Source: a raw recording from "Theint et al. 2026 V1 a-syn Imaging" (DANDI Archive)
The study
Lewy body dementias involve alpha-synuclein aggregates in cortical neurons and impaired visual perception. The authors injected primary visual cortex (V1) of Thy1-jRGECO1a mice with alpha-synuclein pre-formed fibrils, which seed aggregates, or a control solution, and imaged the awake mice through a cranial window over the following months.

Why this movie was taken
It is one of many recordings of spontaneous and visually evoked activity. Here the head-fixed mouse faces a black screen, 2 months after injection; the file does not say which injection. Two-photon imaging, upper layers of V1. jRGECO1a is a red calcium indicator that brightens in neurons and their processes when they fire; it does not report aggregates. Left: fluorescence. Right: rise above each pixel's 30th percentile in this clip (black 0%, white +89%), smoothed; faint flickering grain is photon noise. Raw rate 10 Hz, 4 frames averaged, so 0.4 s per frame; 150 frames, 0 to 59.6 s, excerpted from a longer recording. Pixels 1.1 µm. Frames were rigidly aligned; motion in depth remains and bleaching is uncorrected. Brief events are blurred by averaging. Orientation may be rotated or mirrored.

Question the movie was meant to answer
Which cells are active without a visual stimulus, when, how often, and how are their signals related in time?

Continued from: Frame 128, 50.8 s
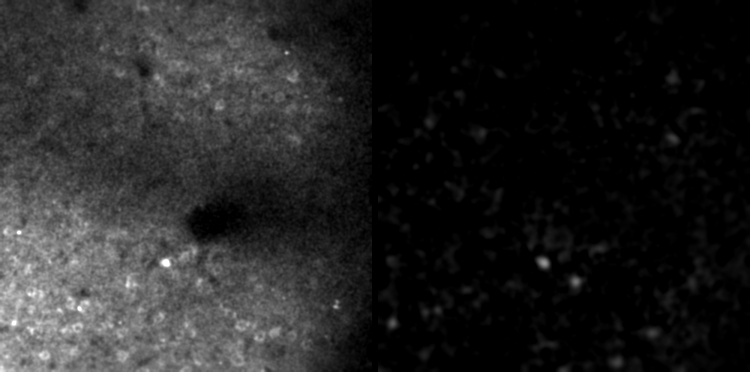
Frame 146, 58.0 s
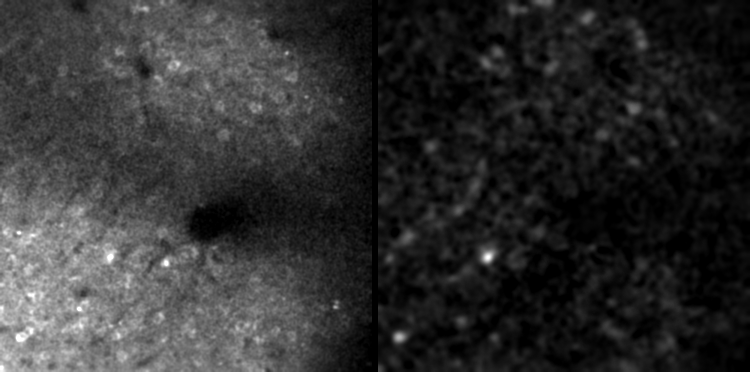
The network goes from near silence to strong local recruitment, first mainly across the vessel and then on the near side, before quieting and ending in a broad, modest rise. At 51.6 to 52.0 s one soma across the vessel saturates the display and several neighbours are raised, including an adjacent pair, over only weakly raised neuropil. Shared local input probably drove them. All are weak by 52.4 s, as expected when calcium is cleared after bursts; one of the pair and another neighbour rise again at 53.2 s.

Two near-side somata about 50 µm apart then fire in sequence over quiet neuropil, one strongest at 52.8 s and the other at 53.6 s. The second is nearly gone by 54.4 s. The first rises again at 54.4, 55.2, 56.4 and 57.6 to 58.0 s, fading in between without following the bright body, so repeated bursts are likely. The compact persistent body seen from 43 to 48 s also reappears, at 53.2 and 57.2 s.

A different near-side soma grows steadily from 56.8 s to strong by 58.0 s, favouring real firing. Neuropil rises on both sides, more across the vessel, perhaps with arousal, but newly sharp rings there and a curved strand along the shadow suggest a focal shift contributes.

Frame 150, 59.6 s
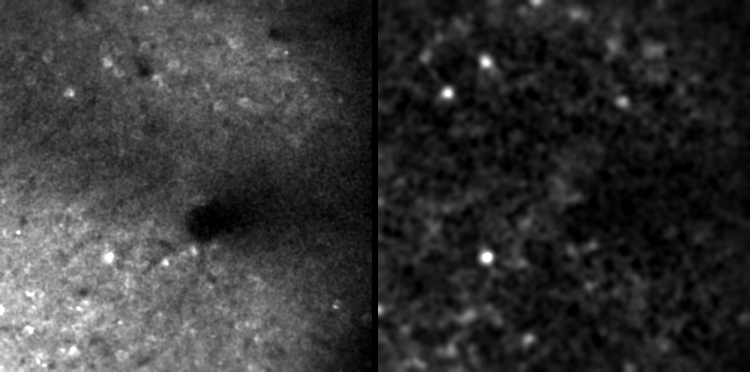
Firing passes through a brief shared activation, a dip, and a final group of strongly active cells. At 58.4 s one soma across the vessel saturates the display with two weaker neighbours, while two near-side somata are bright and neuropil rises on both sides. The bright body beside the vessel stays clearly in view, so movement in depth explains this broad rise poorly and shared input is likelier. By 58.8 s the field falls towards baseline and most of these weaken, but a different near-side soma, at the position of one of the pair from 44.0 s, peaks against that fall and declines through 59.2 s to faint at 59.6 s. That burst and graded decay is the most convincing transient here.

From 59.2 s a compact body across the vessel grows from moderate to saturating by 59.6 s; another about 55 µm away and the near-side soma from 58.0 s follow similar courses. Shared input could drive all three, but the bright body dims and many rings blur, as at 43.2 s, so a focal shift may have revealed them.

Over the minute, activity looks sparse and changing, with small groups overlapping more convincingly than the whole field synchronises.

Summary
Spikes let calcium into upper-layer V1 neurons, brightening jRGECO1a; the signal falls as calcium is cleared. Local recurrent connections, thalamic input and arousal can recruit cells without a visual stimulus. In this movie, activity was sparse and changing. One soma was strongly active at 0.0 s, and small groups then came and went. Three neighbours lit up together at 17.2 s, and four or more somata on both sides of the vessel fired strongly together at 43.6 to 44.0 s. Broader rises in somata and neuropil occurred around 2.8 to 4.0, 13.6 to 14.8, 18.0, 23.2 to 24.0, 28.8 to 30.8, 31.6, 34.4 and 58.4 s, separated by near silence, for example at 24.8, 32.8 and 42.0 s. Somata saturated the display many times, for example at 12.8, 21.2, 29.6, 34.4, 39.2, 44.0 and 52.0 s, usually for one or two frames, as in short bursts. At 59.6 s three somata ended strongly active. A bright body beside the vessel often dimmed as neuropil rose, so movement in depth probably shaped some of these changes, and the focal plane appears to have settled differently after about 42 s.

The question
Partly answered. Neurons on both sides of the vessel are active, usually few at once. About 170 sites showed at least one transient of 35% or more above their surroundings; about half did so only once, and most transients stayed above half height for 0.8 s or less. Loss within a frame or two needs no defocus, because the signal in Thy1-jRGECO1a mice halves in about 0.11 to 0.18 s [PMC6181368]. Convincing cases are the edge soma at 24.4 s, bright over quiet neuropil; the near-side ring decaying from 30.4 to 31.2 s; the soma bursting at 34.0 to 34.4 s; the soma saturating over a silent field at 38.8 s; and the near-side soma peaking at 58.8 s against the field's fall. Cells were active together more often than independent firing would give, even in frames with the bright body in view (31.6, 44.0, 58.4 s). However, nearby cells were on average no more correlated than distant ones, and many groups separate within 0.4 to 0.8 s. Field-wide synchrony is not established, because several broad rises coincide with possible focal shifts. Firing rates per cell cannot be given: cells leave focus, frames average 0.4 s, and sites that never brightened were not counted.

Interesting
First, the bright body tends to dim as neuropil rises (3.2, 29.6 s), though not always (26.4, 31.6, 58.4 s); its changes account for under a fifth of the neuropil variation. A few microns of movement alters small structures far more than cell bodies [PMC7318612], so the body may exaggerate the effect. The animal's movement may shift the tissue and raise arousal together. I am fairly confident about some depth movement, unsure about arousal. Simultaneous pupil and locomotion tracking with a calcium-independent marker would separate them.

Second, two near-side neighbours about 28 µm apart burst together at 12.8 s and again at 44.0 s, one of the most correlated pairs in the field. This could reflect shared input or a direct connection. By contrast, two adjacent rings overlapped only partly, one raised from 29.2 s and the other surging at 30.4 s. Confidence is moderate that the pair repeats, low about why. Longer, faster imaging would test whether it keeps recurring; holographic stimulation could test coupling.

Third, a compact near-side body with faint processes stays raised from 43.2 to 48.4 s and reappears at 53.2 and 57.2 s. It might fire repeatedly, clear calcium slowly, or have drifted into focus when the plane changed. Confidence is low. Volumetric imaging with targeted electrical recording would distinguish these.

